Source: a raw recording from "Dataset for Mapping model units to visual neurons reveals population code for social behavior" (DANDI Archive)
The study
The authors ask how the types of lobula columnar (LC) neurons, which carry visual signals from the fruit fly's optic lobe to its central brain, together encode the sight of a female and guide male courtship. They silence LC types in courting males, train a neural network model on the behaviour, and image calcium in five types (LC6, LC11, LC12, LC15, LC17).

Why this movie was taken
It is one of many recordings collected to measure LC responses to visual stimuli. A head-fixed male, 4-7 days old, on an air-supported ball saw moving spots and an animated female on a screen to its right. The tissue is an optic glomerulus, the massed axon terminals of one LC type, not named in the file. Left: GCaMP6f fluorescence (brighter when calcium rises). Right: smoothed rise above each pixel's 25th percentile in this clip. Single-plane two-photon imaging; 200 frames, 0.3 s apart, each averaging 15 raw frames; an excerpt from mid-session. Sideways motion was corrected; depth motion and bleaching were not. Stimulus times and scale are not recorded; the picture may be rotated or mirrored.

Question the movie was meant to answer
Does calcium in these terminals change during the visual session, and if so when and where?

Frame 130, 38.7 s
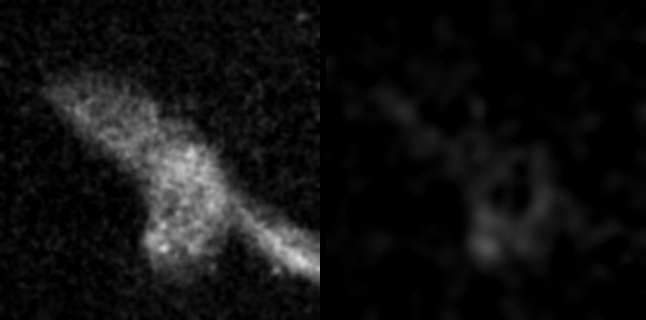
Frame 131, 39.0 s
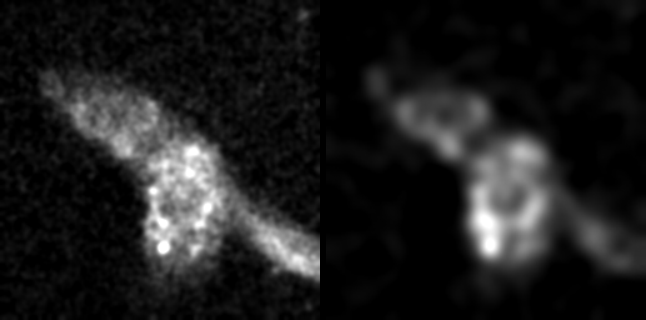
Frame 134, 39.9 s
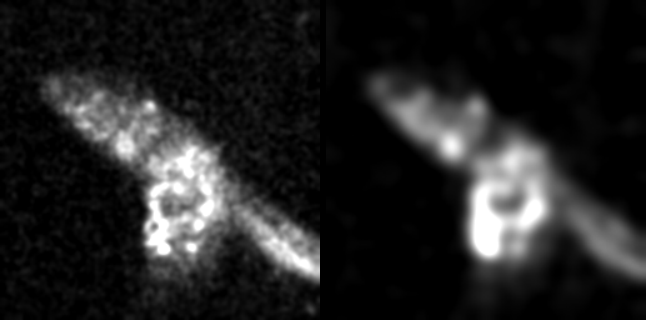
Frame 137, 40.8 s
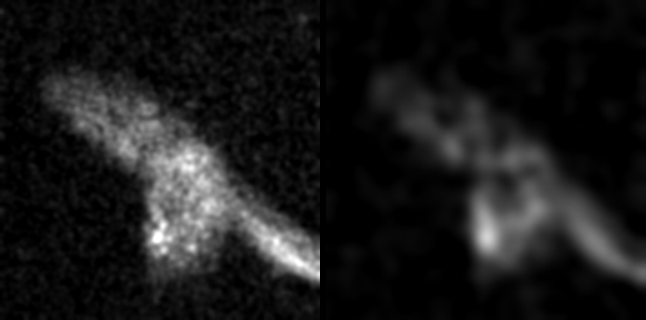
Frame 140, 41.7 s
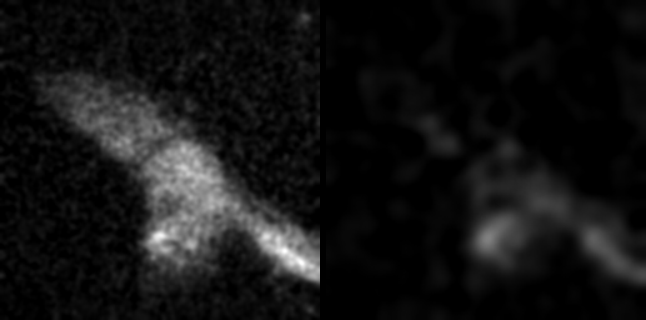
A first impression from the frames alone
A core in the central lobe stays weakly responsive during the strongest event. A loop with a dark core is already present at the first faint rise (38.7 s). It becomes a bright beaded ring at 39.0-39.9 s and is still seen while fading at 40.8 s. At 39.0 s the arm also shows a rim brighter than its middle. The core is not simply empty: earlier notes record it rising with its surroundings at 28.2 s, and GCaMP6f shows labelled tissue there as the ring fades. In other work, single axons of most LC types spread boutons through the glomerulus, so a stable hole in a broad response is unexpected. Inference: the core may hold terminals of LC neurons with other receptive fields, be locally inhibited, or contain neurites with few calcium channels. A depth shift that brings an unlabelled tract or trachea into the plane is a rival explanation.

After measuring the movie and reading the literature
Weak patch in fly visual endings changes between events
In one recording, a small patch of fly visual nerve endings responded weakly inside a bright ring during the strongest calcium event, yet the same patch out-responded its surroundings in one of three earlier events, so it is not permanently weak; why is untested.

Two tests that would settle the cause could not be run: a depth check during the event, which needs a red marker or a volume, and alignment to the stimulus, whose times are not recorded. What follows is what the pixels show.

The weak core is real. In 6 of 6 frames of the strongest event, a patch 16 pixels wide falls further behind its surroundings than in any of 156 non-event frames [35]. Located on some frames and measured on others, its rise is a quarter of the ring's [35]. It is weak, not silent: it rises 23-46 units against 86-127 [5]. The loop at 38.7 s rests on one noisy frame [5].

The tissue is there. The core is as bright as its ring at rest and stays above its resting brightness throughout [5, 11]; fine structure before and after agrees at r 0.95 [18]. A brief depth change locked to the event, filled by stray light, is unlikely but not excluded.

The core is not permanently weak. At 28.2 s it rises by 104 units against 53 [5]. That is a clear reversal in 1 of 3 other events; a second is near equality with little power, and a third is intermediate and undecided [35]. In the 28.2 s event another spot, about 28 pixels away, scarcely responds (ratio 0.07), and that spot is nearly normal in the big event (0.86) [35]. Maps within the big event agree (r 0.82), while earlier events share less, though the nearest shares some (r 0.31-0.40) [11].

Nor is the gap exceptional. Random patterns of the same grain contain one as deep in 10% of draws [30]. The other recordings have gaps in 11 of 23 events [35, 36]. Eight of ten that could be compared refilled in some other event, but six of the eleven dip below rest, as movement would produce. Of the cleaner four, two refilled, in 2 of 5 movies; in rec_16055796 neither did [35, 36]. Repetition of the reversal is therefore modest.

I favour a mosaic: each event recruits different LC axons, whose boutons cross the plane unevenly. This was the first reader's first proposal; a stable core, the other reading, fails. Recruitment is inferred. Event-specific presynaptic inhibition would look the same.

Averaging and smoothing blur boutons but do not explain one gap as its ring brightens; there is no projection, and the excerpt holds four events.

The source paper sums each glomerulus into one trace [15, 33]. The nearest paper opened reports focal receptive fields in about 30% of maps from putative LC6 boutons, with mixed axons [31]. What is left as new is one example in an unnamed glomerulus.

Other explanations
Event-locked depth change, about 15%. Cannot be tested directly: single plane, no red channel. For: depth is uncorrected; stray light could fill a void; in 775 motion alone makes strong deficits [35]. Against: core F stays above rest [11]; 156 non-event frames never go below -30 while the event reaches -103 [35]; resting structure matches before and after [18]; the darkest frames of this movie give deficits of at most 0.20 of local rest [35], but it contains no large dip, so that control is weak.
Event-specific presynaptic inhibition of the core, about 10%. Neurons with inhibitory transmitters innervate the LC6 glomerulus [19]; no measurement here separates this from non-recruitment.
Permanently weak core (few channels, passive neurites), about 5%. Against: reversal at frame 95 [5, 35], which is one event.
Noise alone below 1% (z -9.9 held out) [35]; saturation rejected, since it works against the effect [3].

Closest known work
Nearest: PMC7744102 (Morimoto et al. 2020), passages opened [19, 24, 31]. Putative LC6 boutons imaged separately in the glomerulus; about 30% of the maps are focal, at most about 20 degrees wide; axons strongly mixed. Same: different spots in one glomerulus prefer different stimuli. Differs: mapped stimuli, known type. Left as new here: only an example of a patch, weak in one event and strong in another, in an unnamed glomerulus.
PMC5293491 (Wu et al. 2016), passages opened [20, 25, 32]: most LC axons spread boutons throughout the glomerulus; LC9 and LC10 keep some retinotopy. Anatomy, no activity map in the passages read.
PMC9651947 (Turner et al. 2022), passages opened [26]: averages voxels per glomerulus.
PMC9849133 (synaptic gradients), abstract only [23]: object location becomes synaptic weights.
PMC8270923 (Xenopus olfactory glomeruli), abstract only [16]: asks whether axons within a glomerulus differ in activity; analogous system.

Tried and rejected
Cannot be run: red-marker or volume test of depth during the event; stimulus alignment; single-axon identity; test of inhibition. 
Run and against my reading: reversal clear in only 1 of 3 other events [35]; partial similarity of the two largest event maps [11]; frame-95 hole p 0.04 [30]; 796 holes do not refill (0 of 2) [36]; movement contaminates several holes elsewhere [35]. 
Withdrawn from the first draft: that the core exceeds the ring at 16.2 s (z 0.7 over three frames [11]) and that 3 of 5 movies repeat it without a motion filter. Those comparisons chose the hole and measured its depth on the same frames [13]; held-out versions replace them [35, 36]. 
Rejected: noise, saturation, sideways drift [3, 11, 35]. One literature search for inhibition at LC terminals found nothing direct [28].
Data handling: no projection (single plane). Averaging 15 raw frames and smoothing can blur boutons but do not by themselves explain a gap at this one spot while the ring rises. Rigid registration cannot correct depth or warping. The excerpt limits 'strongest' to these 60 s and to four events.

